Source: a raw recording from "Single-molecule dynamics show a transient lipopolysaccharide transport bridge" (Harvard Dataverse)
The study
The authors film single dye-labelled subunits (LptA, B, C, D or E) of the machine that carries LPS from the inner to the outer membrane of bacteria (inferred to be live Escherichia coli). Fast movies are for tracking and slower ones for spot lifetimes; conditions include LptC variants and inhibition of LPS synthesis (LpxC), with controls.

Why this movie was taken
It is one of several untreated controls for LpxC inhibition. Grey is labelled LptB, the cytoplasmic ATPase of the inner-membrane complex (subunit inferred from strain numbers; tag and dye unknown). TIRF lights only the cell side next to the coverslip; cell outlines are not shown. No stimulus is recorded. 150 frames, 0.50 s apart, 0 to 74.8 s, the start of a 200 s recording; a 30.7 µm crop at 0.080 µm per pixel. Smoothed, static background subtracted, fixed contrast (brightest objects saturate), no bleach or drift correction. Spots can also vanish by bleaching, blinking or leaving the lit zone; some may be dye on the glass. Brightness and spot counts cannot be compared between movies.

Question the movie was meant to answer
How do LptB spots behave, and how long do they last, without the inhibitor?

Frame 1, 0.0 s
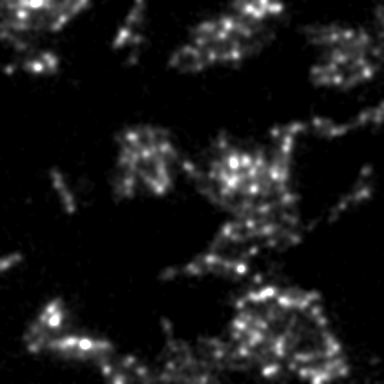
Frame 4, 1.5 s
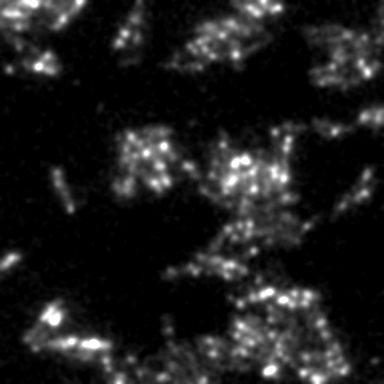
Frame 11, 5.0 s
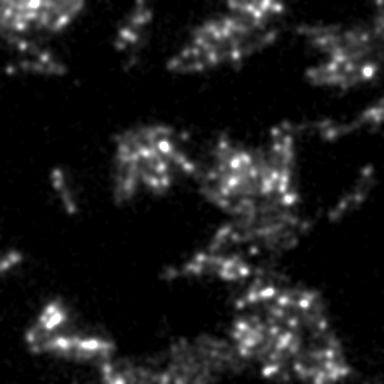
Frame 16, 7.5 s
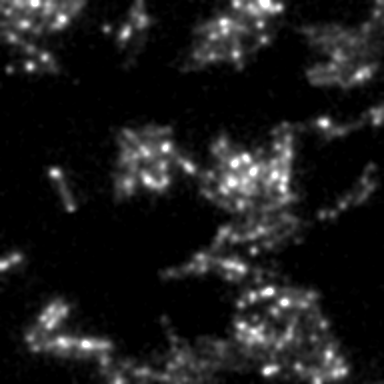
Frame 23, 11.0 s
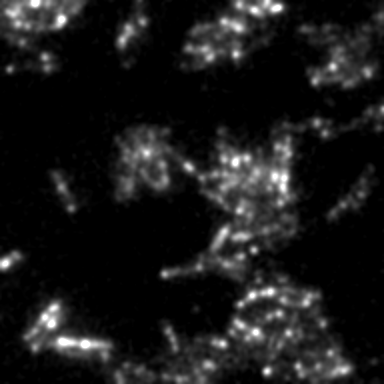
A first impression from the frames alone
The cleanest new arrival of LptB lands where LptB had already been held, after about 20 s of near emptiness. Seen: a compact spot near this end is visible from 0 s to about 34-36 s. By 38 s only a faint strip remains. At 59.2 s a spot appears abruptly, and it lasts to 74.8 s. Read by eye from the sheets, the new spot is within about 0.2-0.4 µm of the old one. The notes treat 59.2 s as a fresh capture and do not mention the earlier occupancy. Known: LptD/E sites in the outer membrane move very little, so a bridge end could stay in place while inner-membrane LptB comes and goes. Inference: one anchored site may be empty for about 20 s and then catch another complex. A long dye dark state, a cell pole or septum that concentrates membrane protein, or chance in a narrow cell would also fit.

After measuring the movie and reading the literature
A transport-protein spot returns to one place
In one thin bacterium, bright spots of the transport protein LptB stopped at the same place three times in 75 seconds, but across six movies such returns are not clearly more common than chance, so this one case does not show lasting docking points.

Two decisive tests could not be run: imaging LptB together with LptD, and repeating the count in LptC mutants that cannot bridge. The population test that could be run does not clearly support lasting docking points.

LptB powers lipopolysaccharide export from the inner membrane. When its complex joins the bridge to the outer membrane it is expected to stop moving. The question is whether a stopped LptB marks a docking point that is used again.

The first reader saw a spot near one end of a slender cell, a near-empty interval of about 20 s, and a new spot at 59.2 s close by. The arrival is real: the signal more than doubles in one frame and lasts to the end. The earlier history differs. Difference images across brightness steps separate two positions about 0.4 µm apart. B was bright until 14 s, visited for 2 s from 34.1 s, and filled at 59.2 s. Most of what looked continuous from 14 to about 30 s was a dimmer spot at A. The gap is not quite empty, since dim signal stays near A.

In this one cell the three step positions at B agree within 0.03-0.04 µm, with aperture steps of 110, 110 and 119 grey units. Other fits are less tidy: some positions differ by about 0.1 µm, and a fixed-position decomposition gives unequal heights. Drift and enlargement do not explain the match, though smoothing blends A and B.

The case was selected from many. In three untreated movies, 32 of 445 vacated sites had a persistent return within 0.16 µm after at least 10 s, and 5 had two or more. The 37 return pairs compare with 30.1 expected from mobile spots (ratio 1.23, 95% interval 0.83-1.69). Within 0.08 µm it is 13 against 8.1, leaning towards real reuse but not significant. Inhibited cells gave only 4 returns, too few to compare.

One measurement counts against the chance account: while B was empty, only 3 of 186 weak detections in the strip lay within 0.2 µm of it, although light at A may mask them. The movement-like streak at 34 s argues against pure blinking for that visit, but not for the 59.2 s arrival.

I favour selected coincidence (about 45%), with a reused anchor (24%), a long dark state (21%) and a pole or lighting effect (9%) open. The cause is untested. The nearest paper opened says outer-membrane docking points do not appear limited (PMC11898776). The source paper could not be opened, so whether it already reports site reuse is unknown.

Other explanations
1. A fixed docking point (for example LptDE) catching successive LptB complexes: about 24%. For: 0.03-0.04 µm agreement in 1 cell; a molecule apparently moving in for 2 s at 34 s; few other detections at B. Against: no clear population excess; residual dim signal at A; PMC11898776 reports that outer-membrane docking points do not appear limited, which gives no reason for one to be favoured. Decisive tests not possible here: LptD label, LptC variant. Inhibited movies have too few returns (4) to decide either way.
2. One labelled molecule stayed and went dark, then bright: about 21%. For: single-frame loss at 28/29 and gain at 119, similar step sizes, no approach streak at 119, enrichment within 0.08 µm at 2-5 s gaps (4 vs 1.0 untreated, 2 vs 0.2 inhibited; small counts, and broken tracks also contribute). Against: a 45 s dark time would be needed from 14 to 59 s unless the 34 s visit was the same molecule, and that visit looks like movement. Dye photophysics untested.
3. Pole, septum or uneven lighting concentrating spots: about 9%. For: A and the lower spot lie 0.3 and about 0.45 µm from the ends of the strip. Against: B is 0.68 µm in and few weak detections fall there. No cell outlines.
4. Drift, enlargement, smoothing, splicing: about 1%.

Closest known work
NEAREST OPENED: PMC11898776 (keyword passages): live E. coli LPS transport; LptD is found throughout the cell periphery, docking points 'do not appear to be limited', bridge formation is the proposed control step. Same: where bridges can form. Differs: bulk LPS, no single-site return. Left as new: only a one-cell description of LptB returning to one position, cause unknown.
PMC5147803 (opened): FepA and TonB confined to about 0.18 and 0.27 µm radius. Same: envelope proteins stay in small regions. Differs: no return after absence.
PMC3637615 (opened): OmpA-mCherry shows no diffusion beyond about 100 nm. Differs: no partner recapture.
PMC10842706 (source, not openable): same system; whether it tests site reuse is unknown.
PMC8727689 (search opening only, not opened): LPS-dependent Lpt complex stability, by degradation of components; no site imaging mentioned in the part seen.

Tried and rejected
- One long early spot from 0 to 36 s: rejected; two sites plus a 2 s visit.
- Reference fits to three of four spots failed; only the spot at (201, 177) gave a usable width, 2.89 px.
- Chance from cell area alone gave an apparent excess: 38 vs 12.0 pairs. Rejected because mobile spots already predict 29.5.
- Different selections of the pooled test: 38 vs 29.5, 40 vs 30.8 for gaps >=5 s (sum of a check rows), 37 vs 30.1 for gaps >=10 s. All lean above chance (ratios 1.2-1.3); none is significant.
- Within 0.08 µm: 14 vs about 8 (the strongest result for site memory), 11 vs 8.4, 13 vs 8.1.
- Inhibited, gaps >=5 s: 9 vs about 4.9, including 5 vs 0.4 within 0.08 µm at 10-20 s gaps; with gaps >=10 s and the stricter darkness rule of a check, 4 vs 2.6. Unstable, so not used.
- The mobile-spot baseline may include flicker of resident spots, which would hide some true returns.
- Not available: the remaining 125 s, two-colour data, LptC variants, raw unsmoothed pixels.

